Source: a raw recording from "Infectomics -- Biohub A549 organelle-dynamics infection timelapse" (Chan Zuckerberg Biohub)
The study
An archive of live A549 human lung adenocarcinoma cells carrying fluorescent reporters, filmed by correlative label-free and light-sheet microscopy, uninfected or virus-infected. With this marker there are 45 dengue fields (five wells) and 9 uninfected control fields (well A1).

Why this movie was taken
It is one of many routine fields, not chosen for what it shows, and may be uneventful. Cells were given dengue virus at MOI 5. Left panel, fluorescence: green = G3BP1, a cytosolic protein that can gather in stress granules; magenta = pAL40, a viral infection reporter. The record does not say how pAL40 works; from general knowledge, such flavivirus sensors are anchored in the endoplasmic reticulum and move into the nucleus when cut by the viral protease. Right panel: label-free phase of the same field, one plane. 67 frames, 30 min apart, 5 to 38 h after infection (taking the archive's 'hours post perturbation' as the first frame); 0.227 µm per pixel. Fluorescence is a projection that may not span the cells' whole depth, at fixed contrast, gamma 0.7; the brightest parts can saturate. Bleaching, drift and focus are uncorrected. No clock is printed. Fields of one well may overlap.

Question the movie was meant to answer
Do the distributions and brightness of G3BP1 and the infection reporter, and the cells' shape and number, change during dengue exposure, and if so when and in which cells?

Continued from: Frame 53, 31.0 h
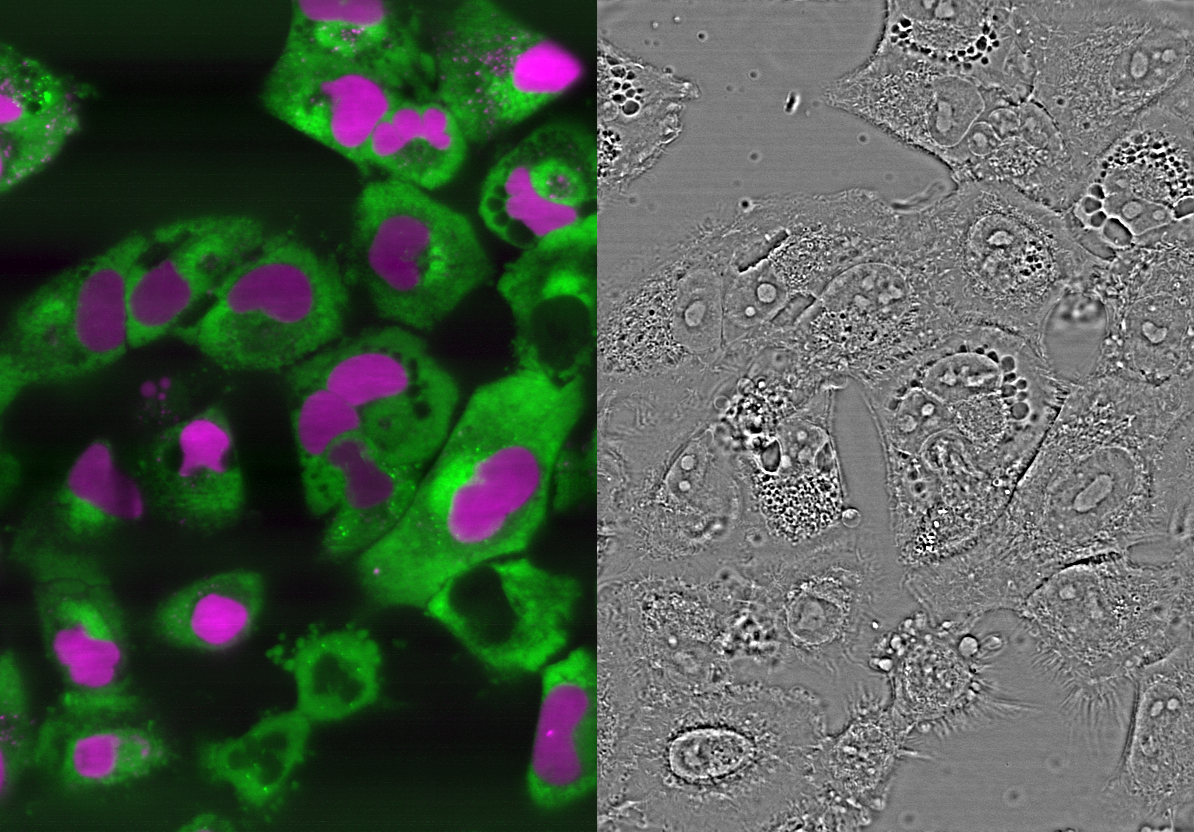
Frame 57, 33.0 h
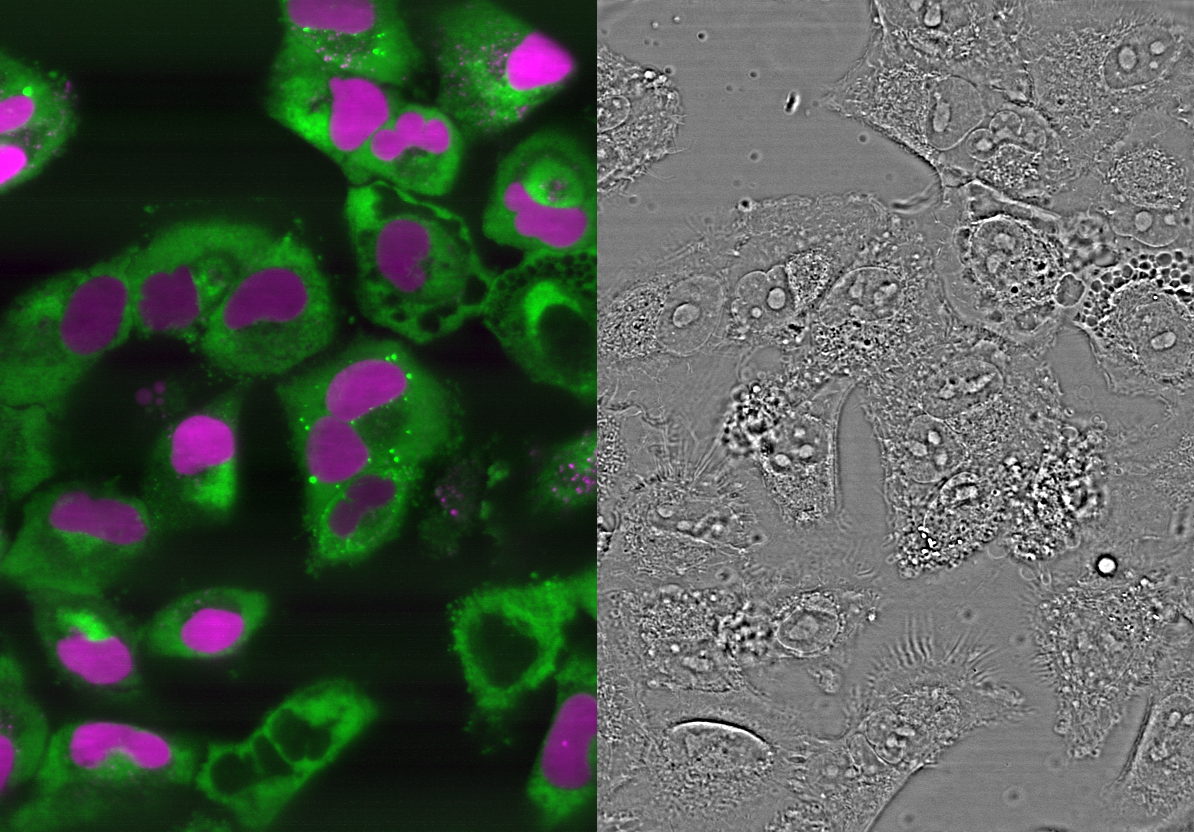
The large right-hand cell dies quickly once its second G3BP1 pulse has cleared, so granule clearance was not lasting recovery. Still spread at 31.0 h, it is a shrunken, densely blebbed body by 31.5 h with a condensed pAL40 nucleus. Nuclear pAL40 fades by 32.0 h, G3BP1 dims as the corpse flattens at 32.5 h, and both soluble pools are almost gone by 33.0 h, leaving pAL40 puncta. Apoptosis followed by membrane rupture probably explains this; dengue is a plausible trigger, since the nucleus had long held pAL40.

Vacuolation proves reversible: the binucleate cell clears its vacuoles by 31.5 h, the lobed-nucleus cell by 32.0 h and the survivor left of the central gap by 33.0 h. Meanwhile a G3BP1-rich right-edge cell, whose nucleus lacks pAL40, vacuolates from 32.0 h, and its pAL40-positive neighbour follows. This weakens my 31.0 h link to viral ER remodelling, though that cell may be unable to report infection.

The binucleate cell starts another G3BP1 pulse, with sharp foci around its nuclei from 32.5 h.

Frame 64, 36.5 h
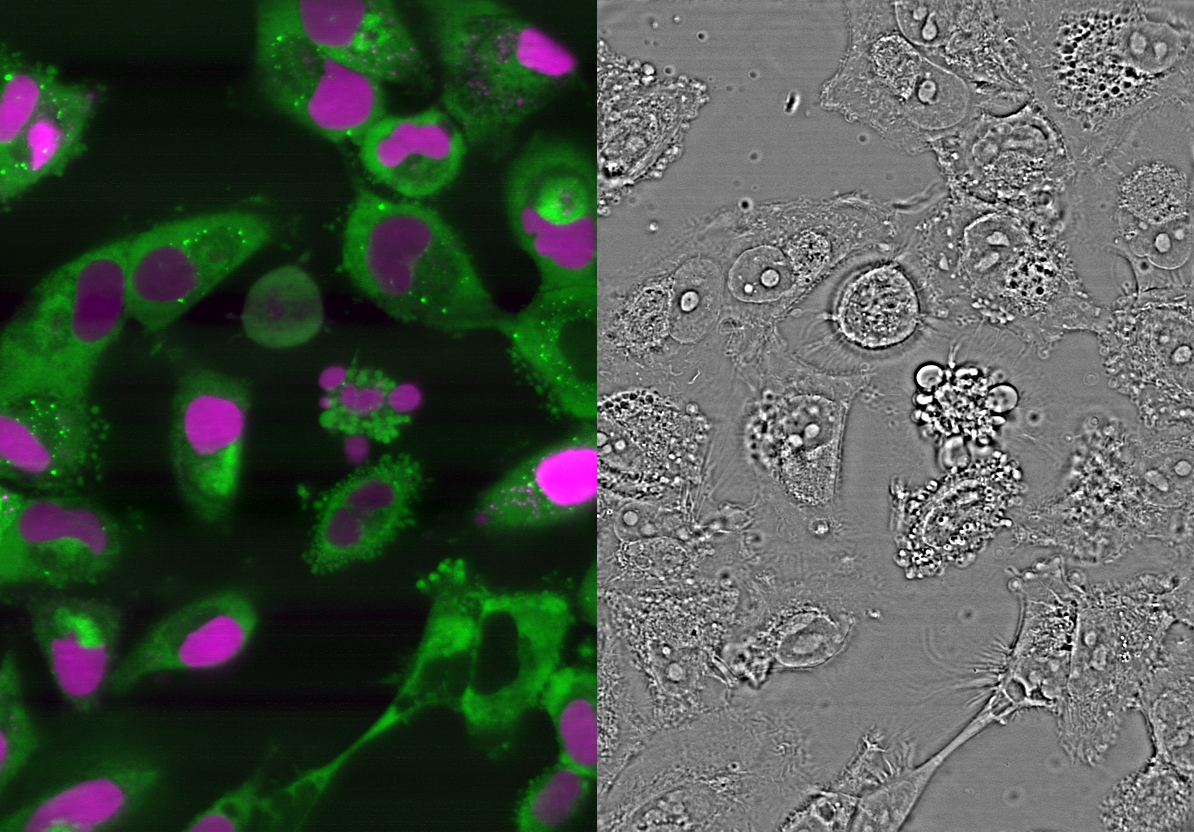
The binucleate cell dies, with the same sequence as the large right-hand cell. Its foci thin out and its cytosol is nearly smooth by 35.5 h, it contracts by 36.0 h, and by 36.5 h it is a blebbed cluster carrying several round pAL40-filled bodies, probably nuclear fragments. This fits apoptosis; soluble reporter has not yet leaked out. Two deaths soon after G3BP1 pulses clear suggest, but cannot prove, that recovery attempts are failing. Its lower neighbour remains whole, with blebs around its edge.

The right-hand nucleus of the upper-left row gives way by 35.0 h to mixed G3BP1 and pAL40, and the cell stays round until 36.5 h without dividing. That is longer than most earlier divisions here, so mitosis may be delayed.

Vacuoles clear from the right-edge G3BP1-rich cell and its neighbour by about 34 to 35 h, and both then form fine foci. A pAL40-positive upper-right cell becomes heavily vacuolated. Below, one daughter of the left G3BP1-rich cell joins the right G3BP1-rich cell by about 34 h. As it moves off, the G3BP1-filled neck between it and its sister stretches into a thin tether by 36.5 h, either a trailing process or a bridge left unsevered since division. These nuclei still lack pAL40.

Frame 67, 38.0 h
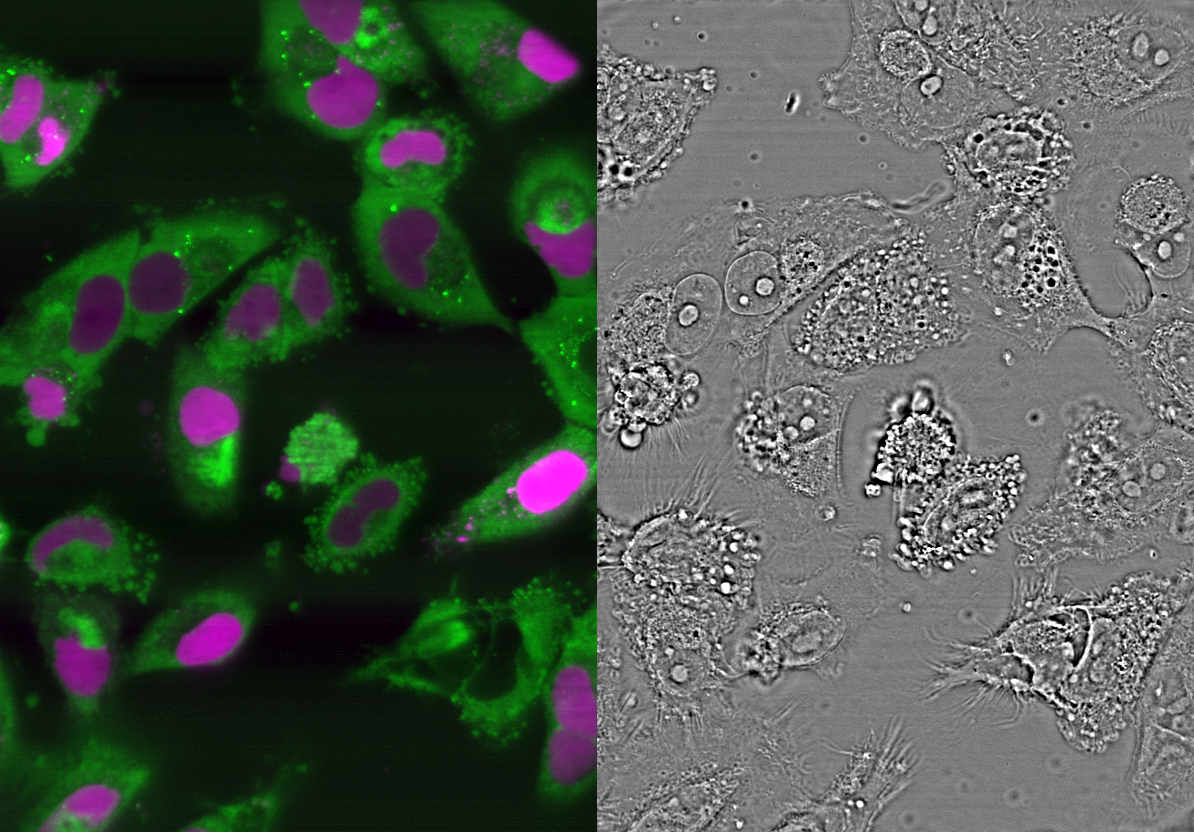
The delayed mitosis finishes: the round cell of the upper-left row cleaves amid vigorous blebbing at 37.0 h, and by 37.5 h two daughters have pAL40-containing nuclei that exclude G3BP1. Their boundary is less clear by 38.0 h, so incomplete separation is possible.

Another pAL40-positive cell dies, at the left edge. Still spread with many G3BP1 foci at 37.5 h, it is a blebbed cluster with a condensed pAL40 body by 38.0 h, so granule clearance need not come before death. The binucleate corpse loses most pAL40 bodies but retains G3BP1, while its blebbing neighbour survives with intact nuclei. The upper-right cell clears its vacuoles by 37.5 h. Below, the tether between the G3BP1-rich sisters breaks or detaches by 37.0 h; one retracts against the right G3BP1-rich cell, then extends again, while the other leaves a thin stub near the border. Neither gains nuclear pAL40.

Across the movie, nuclear pAL40 rises cell by cell, G3BP1 condenses in asynchronous pulses, and deaths become frequent from 27 h. Uninfected fields of the same experiment keep dim nuclei and smooth G3BP1, which ties the reporter change to dengue exposure; what killed each cell is still not shown.

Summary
Dengue translates and replicates on ER membranes; its protease probably frees pAL40 to enter nuclei, while stalled translation can gather G3BP1 into stress granules. At 5 h, G3BP1 is diffuse and most pAL40 lies in cytoplasmic puncta beside dark nuclei. Nuclear pAL40 becomes convincing by 8.5 h, as with a similar reporter (about 8 h, PMC9640912), then spreads cell by cell; by 22 h most cells have it. Mitosis mixes the pool through the cell, and daughter nuclei recover it within about half an hour.

G3BP1 condenses from 9.5 h, asynchronously: some pulses last under an hour, while other foci persist for many hours. Cells keep moving and dividing. One G3BP1-rich cell with almost no pAL40 dies at 15–16.5 h; from 27 h, deaths with blebbing and shrinkage become frequent among pAL40-positive cells. Reversible vacuoles appear from 29 h. By 38 h, survivors include a blebbing cell with intact nuclei, and the G3BP1-rich family below the centre still lacks nuclear pAL40.

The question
Largely yes for distribution. pAL40 moves from puncta (5 h) to many nuclei (13 h) and most nuclei (22 h), and G3BP1 forms foci in individual cells (11, 13, 21.5, 27 h). In three uninfected fields of the same experiment, sampled from 5 to 38 h, nuclei stay dim, G3BP1 stays smooth and no blebbed corpses like these were seen, while a field from another dengue well shows nuclear filling, foci and late deaths. The nuclear change is therefore tied to dengue exposure; infection of each cell was not stained, and G3BP1-rich cells without pAL40 also occur uninfected, so such cells probably cannot report. Granules and nuclear pAL40 are not tightly coupled: granules form with or without it, and many positive cells lack them. Nuclear brightness rises in most cells, but bleaching and saturation limit comparison of totals. Shape changes through mitosis, blebbing, vacuolation and death (27, 31.5, 36.5, 38 h). Divisions and deaths both occur, but border crossing and field shifts prevent a net count.

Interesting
1. Death after granules clear. The upper-right G3BP1-rich cell (cleared by 13 h, dead by 15.5 h), the cell left of the central gap (foci faded after 23.5 h, dead by 27 h), the large right-hand cell (31–31.5 h) and the binucleate cell (35.5–36.5 h) die after G3BP1 foci fade. Restored translation might permit death programmes, or failing cells might lose granules. Low confidence: the delay varies from about half an hour to a few hours, earlier pulses cleared without immediate death, and a left-edge cell dies at 38 h with foci present half an hour before. Track many infected and control cells with translation and caspase reporters, and inhibit PKR.

2. Reversible vacuoles. Several cells fill with G3BP1-free compartments and clear them within hours (29–37.5 h), including one lacking nuclear pAL40. Zika makes ER-derived vacuoles that end in death (PMC6971992); here many cells recover. An uninfected cell showed only a few small vacuoles. The reversibility is clear; the origin is not. Use ER and endosome markers, with viral antigen staining.

3. Division errors. One cell apparently leaves an anucleate fragment (12 h), then fuses back into a binucleate cell (14.5 h), and lobed or fragmented nuclei appear elsewhere. Lobed and multiple nuclei are also common in the uninfected fields, so A549 instability may suffice; infection or imaging light could add to it. The binucleate outcome is fairly certain, the cause unknown. Compare error rates using chromatin and membrane markers in infected, uninfected and less-illuminated fields.

